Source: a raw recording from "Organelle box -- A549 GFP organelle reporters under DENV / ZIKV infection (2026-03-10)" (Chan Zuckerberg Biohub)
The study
Live A549 human lung adenocarcinoma cells, each well carrying one GFP-tagged organelle marker, were imaged in 3D on a spinning-disk confocal under four conditions: two uninfected replicate wells, Dengue virus and Zika virus. The collection allows organelles and cell shape to be compared over time with and without infection.

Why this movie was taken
It is one of 31 uninfected control fields with this marker (wells A2 and B2; this one is B2), for comparison with 16 Dengue and 16 Zika fields. No virus was added. Left: GFP-tagged H2BC21, marking chromatin, as a maximum projection that may not span the cells' whole depth; gamma 0.7, fixed contrast, brightest parts can saturate. Right: label-free phase reconstructed from brightfield, one plane of the same field. Scale 0.353 µm per pixel. Only 4 frames, at 0, 6, 12 and 18 h after the first frame, so cells can move, divide or detach unseen between frames. No correction for bleaching, drift or focus was added. Fields of one well may overlap and are not independent replicates. The field was not chosen for what it shows and may be uneventful.

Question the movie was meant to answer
Without virus, what do the chromatin signal, nuclear shape and number, and the cells in phase look like over 18 h, and what, if anything, changes between frames?

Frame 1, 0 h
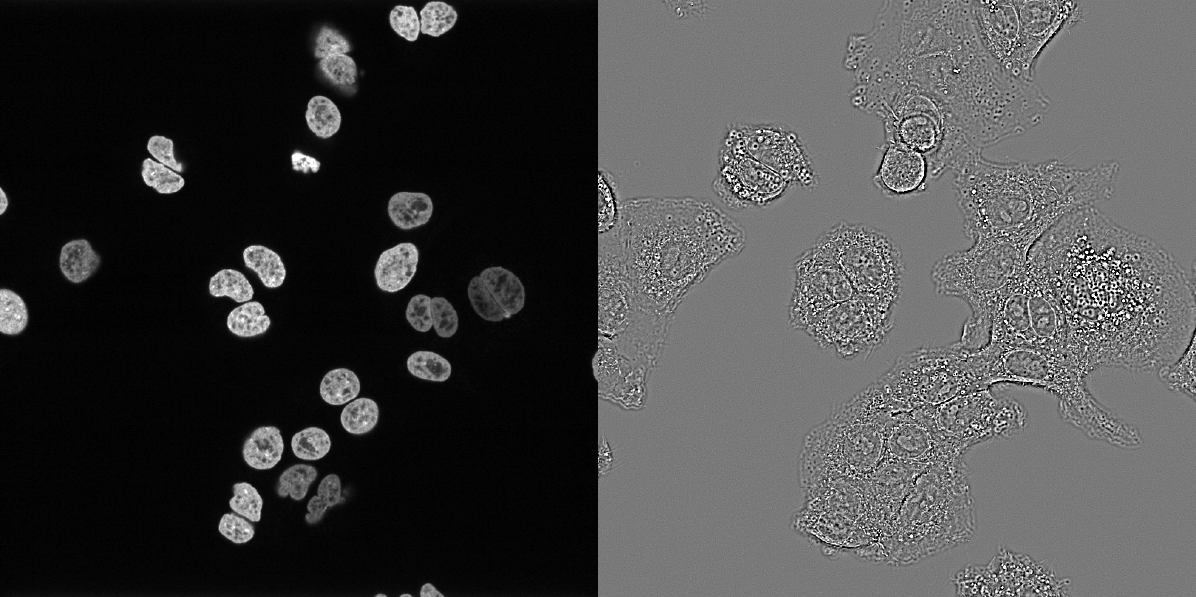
These A549 cells are lung adenocarcinoma cells growing as small epithelial islands, and the GFP-tagged histone H2BC21 is built into their nucleosomes, so its signal follows the DNA and its packing. Most cells are in interphase: their smooth oval or indented nuclei hold finely textured chromatin with dark gaps, the larger ones probably nucleoli, which contain little histone. In phase, the cells lie flat and spread, with thin margins and many granules, and there is open substrate left to grow into.

One cell stands apart. It has rounded up at the edge of a spread neighbour, and its chromatin is a small, ragged, very bright mass. That fits mitotic condensation, probably prometaphase or metaphase, though a dying cell with a shrunken nucleus could look similar; the next frame may help decide. Several nuclei sit in close pairs, perhaps sisters from recent divisions. A very large cell packed with vesicles has a broad, dim nucleus split by a cleft, or two nuclei pressed together, suggesting a polyploid or stressed cell of the kind seen in uninfected A549 cultures.

With no virus added, this field shows how much division, death, movement and nuclear variation occur anyway, the baseline for judging Dengue and Zika effects.

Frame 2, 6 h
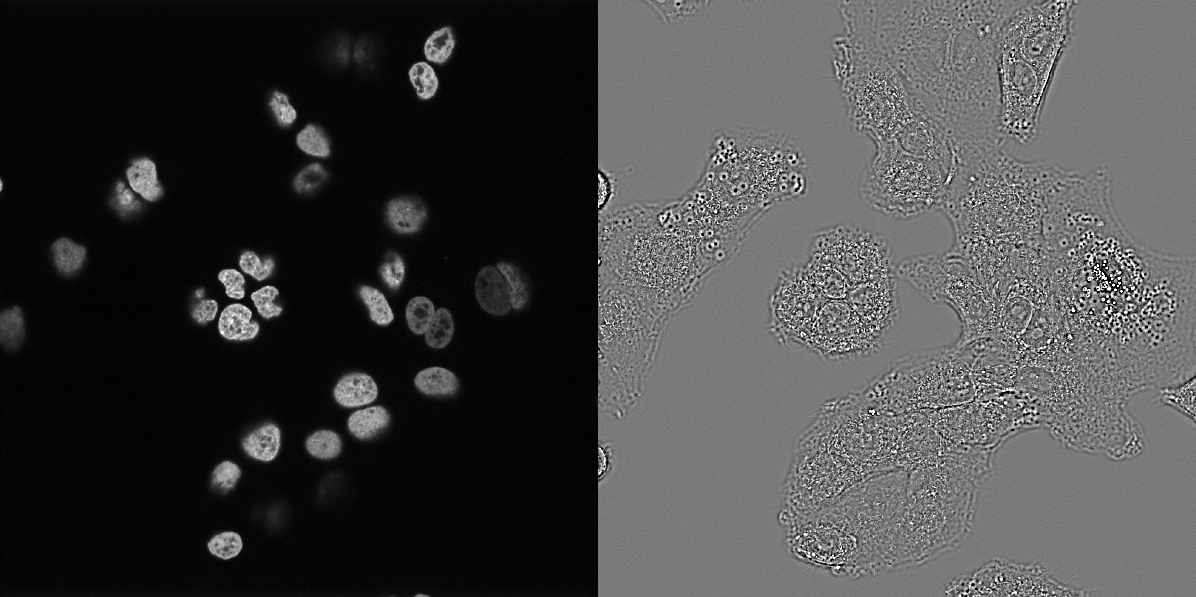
The control cells are cycling. The rounded cell is gone, and where it and its neighbour lay there are now three interphase nuclei in spread cells. This supports mitosis over death, with its condensed chromatin divided between two daughters that have since flattened.

The isolated small island went from three nuclei to five with open substrate still around it, so two of its cells probably divided unseen. Its nuclei are now mostly smaller, and several are deeply notched or lobed, perhaps because they re-formed recently or are crowded; one large notched nucleus probably never divided. A large nucleus near the vesicle-packed cell also appears replaced by two smaller ones, a likely further division.

The vesicle-packed cell survives, its dim nucleus now looking more like two overlapping bodies, favouring binucleation. The formerly separate pair of cells has spread to meet the sheet beside it. Several nuclei are blurred and faint, which suggests a focus shift rather than histone loss.

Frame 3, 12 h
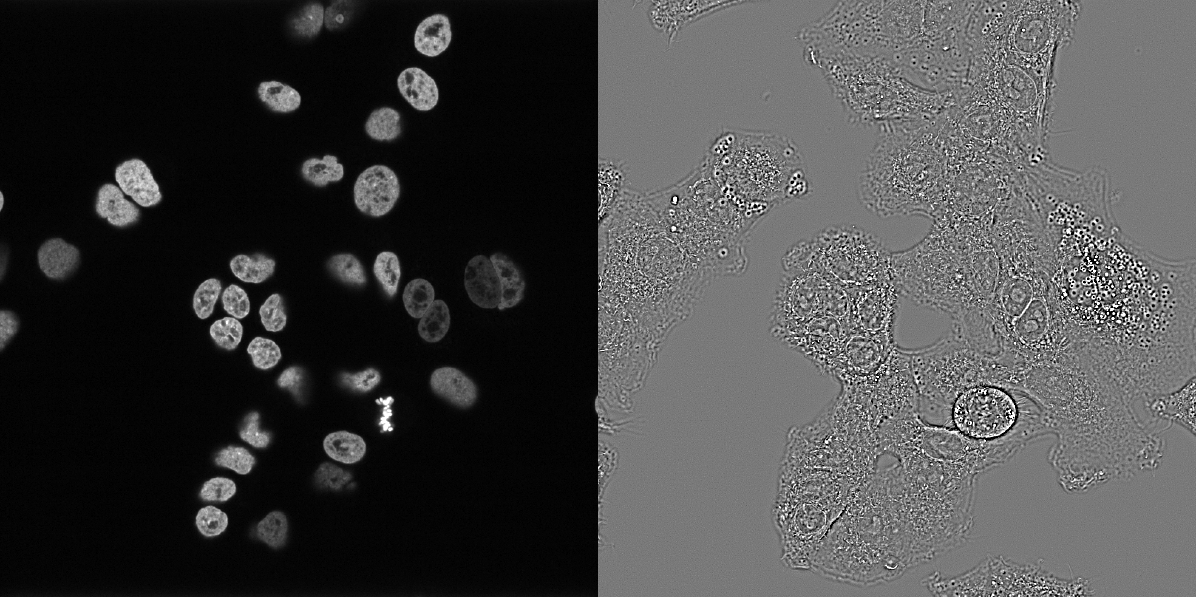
The control culture is still proliferating: a cell in the central sheet has entered mitosis. It has rounded up, and its histone signal is packed into a very bright bar about 14 µm long and 4 µm wide, with knobbly ends. This is probably a metaphase plate seen edge-on, or late prometaphase with some chromosomes not yet aligned. The bar is a single mass, so the sister chromatids have not visibly separated.

The small island now has six nuclei. Its large notched nucleus is no longer recognisable and smaller ones lie nearby, so that cell probably divided unseen, although a nucleus arriving from a neighbour is possible. The lower part of the sheet has also gone from eight nuclei to ten, counting the mitotic cell, which suggests about two more unseen divisions there. Most island nuclei are smoother than at 6 h, consistent with lobes relaxing as nuclei expand after mitosis. The island has also spread into the sheet, enclosing a patch of bare substrate.

The vesicle-packed cell has not divided; its vesicles look slightly more extensive and its two dim nuclei clearer. Some nuclei that were nearly lost at 6 h are visible again and others have sharpened, although several remain blurred; this supports a focus effect.

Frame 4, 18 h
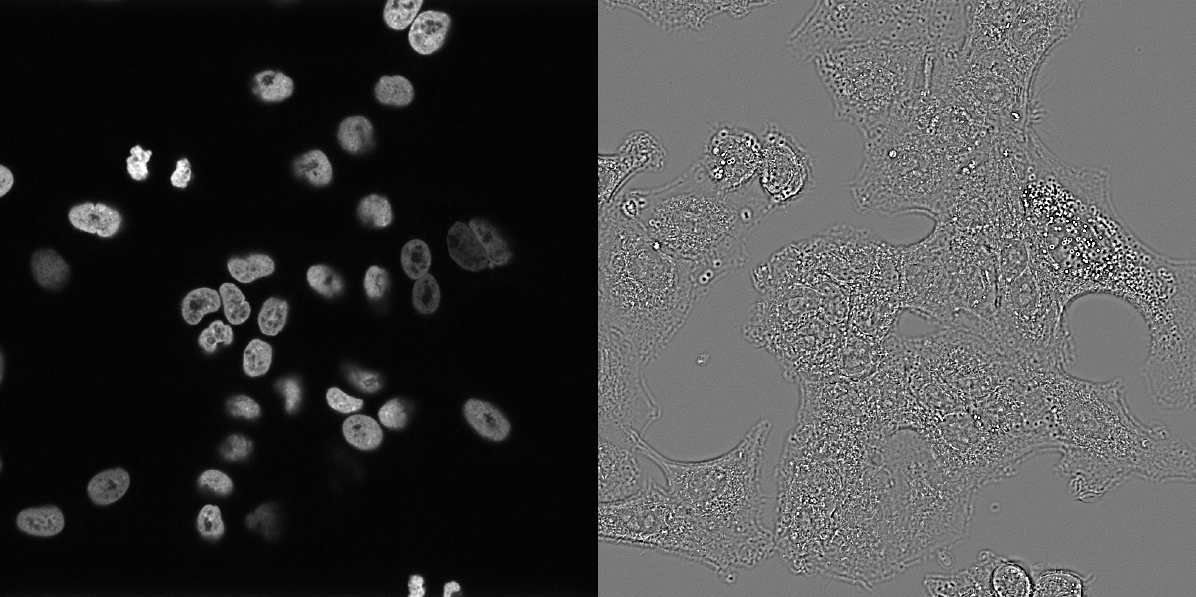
The control culture is still dividing, and the metaphase-like cell has probably finished mitosis: its bright bar is gone, and two interphase nuclei now flank its former position in flattened cells. At the upper left, one nucleus of a close pair has been replaced by two compact, bright, ragged chromatin masses in adjoining rounded cells. This fits late telophase or very early G1, with chromatin still decondensing and daughters not yet respread; paired apoptosis is less likely. A similar pair at the lower edge is probably another division, but is cut off.

The island keeps six nuclei, mostly larger, as expected of interphase growth or flattening. However, one has become deeply lobed and another kidney-shaped without dividing, which weakens my idea that lobes simply relax after mitosis. Crowding or cytoskeletal forces may reshape them.

Neighbouring cells have nearly closed the enclosed gap, and spread cells have migrated in at the lower left. The binucleate, vesicle-packed cell survives undivided but has partly retracted, exposing a rounded patch of substrate.

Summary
The H2BC21 tag sits in nucleosomes, so it follows DNA through the cell cycle: textured in interphase, dense and bright in mitosis. Over 18 h these uninfected A549 cells divided, spread and joined their islands.

At 0 h one rounded cell held condensed chromatin; by 6 h interphase nuclei in spread cells lay in its place, favouring mitosis over death. The small island went from three nuclei to five at 6 h and six at 12 h, probably by unseen divisions. Between 6 and 12 h the lower sheet also gained about two nuclei, again probably by division. At 12 h a rounded cell in the sheet held a metaphase-like plate, and by 18 h two nuclei flanked its former position. At 18 h paired compact chromatin masses at the upper left fit a late division, with a probable second, cut-off pair at the lower edge.

Meanwhile spreading cells narrowed the gaps between islands, and others moved in at the lower left by 18 h. The vesicle-packed, apparently binucleate cell never divided and had partly retracted by 18 h.

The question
The movie answers this partly. All four frames show mostly oval, textured interphase nuclei, with some notched or lobed, and granular, spread cells. Visible nuclei rise from roughly 30 to roughly 40, through division and entry of neighbours, although blurred and edge nuclei make the count approximate. Condensed chromatin appears at 0, 12 and 18 h. Cells cover roughly half of the field at 0 h and 70% at 18 h. No death is certain.

Six-hour gaps leave lineages, mitotic duration and most divisions inferred. Nuclei are sharpest at 0 h and more often blurred later, most at 6 and 18 h; another field of this well shows the same pattern. The typical nuclear signal also falls by about a third from 0 to 18 h, but with focus changing and bleaching uncorrected this cannot be read as histone loss. One control field also cannot show how infection differs; that needs matched Dengue and Zika fields.

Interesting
1. The vesicle-packed cell keeps two dim nuclei in every frame, at about 0.3 of the typical nuclear signal. Each is at most about 1.5 times the typical area, so spreading DNA over broad nuclei is unlikely to explain this alone; low tag expression is a better guess, and a neighbouring pair is also dim. One of the two is consistently brighter, which a shared cytoplasm does not readily explain, so two overlapping cells remain possible; I am only moderately confident that it is binucleate. It may be polyploid and arrested or senescent. Alternatively, A549 cells made quiescent by long culture accumulate lipid and multilamellar bodies (PMC5085087), and these vesicles could be similar. Test with a membrane marker, DNA stain, a neutral-lipid dye, EdU, p21 and senescence-associated β-galactosidase.

2. All three original island cells may have divided within 12 h, with no nuclei added by 18 h. They could be clonal relatives with correlated cycles. Confidence is low: the numbers are tiny and a nucleus could have entered. Test with 10-minute imaging and FUCCI lineage tracking.

3. Island nuclei change between smooth, kidney-shaped and lobed, including between 12 and 18 h without a change in number. Crowding or cytoskeletal force might deform them, or lamina defects might make them soft. I am confident of the shape changes but not the cause. Test with lamin A/C and actin imaging, and with myosin or microtubule inhibitors.

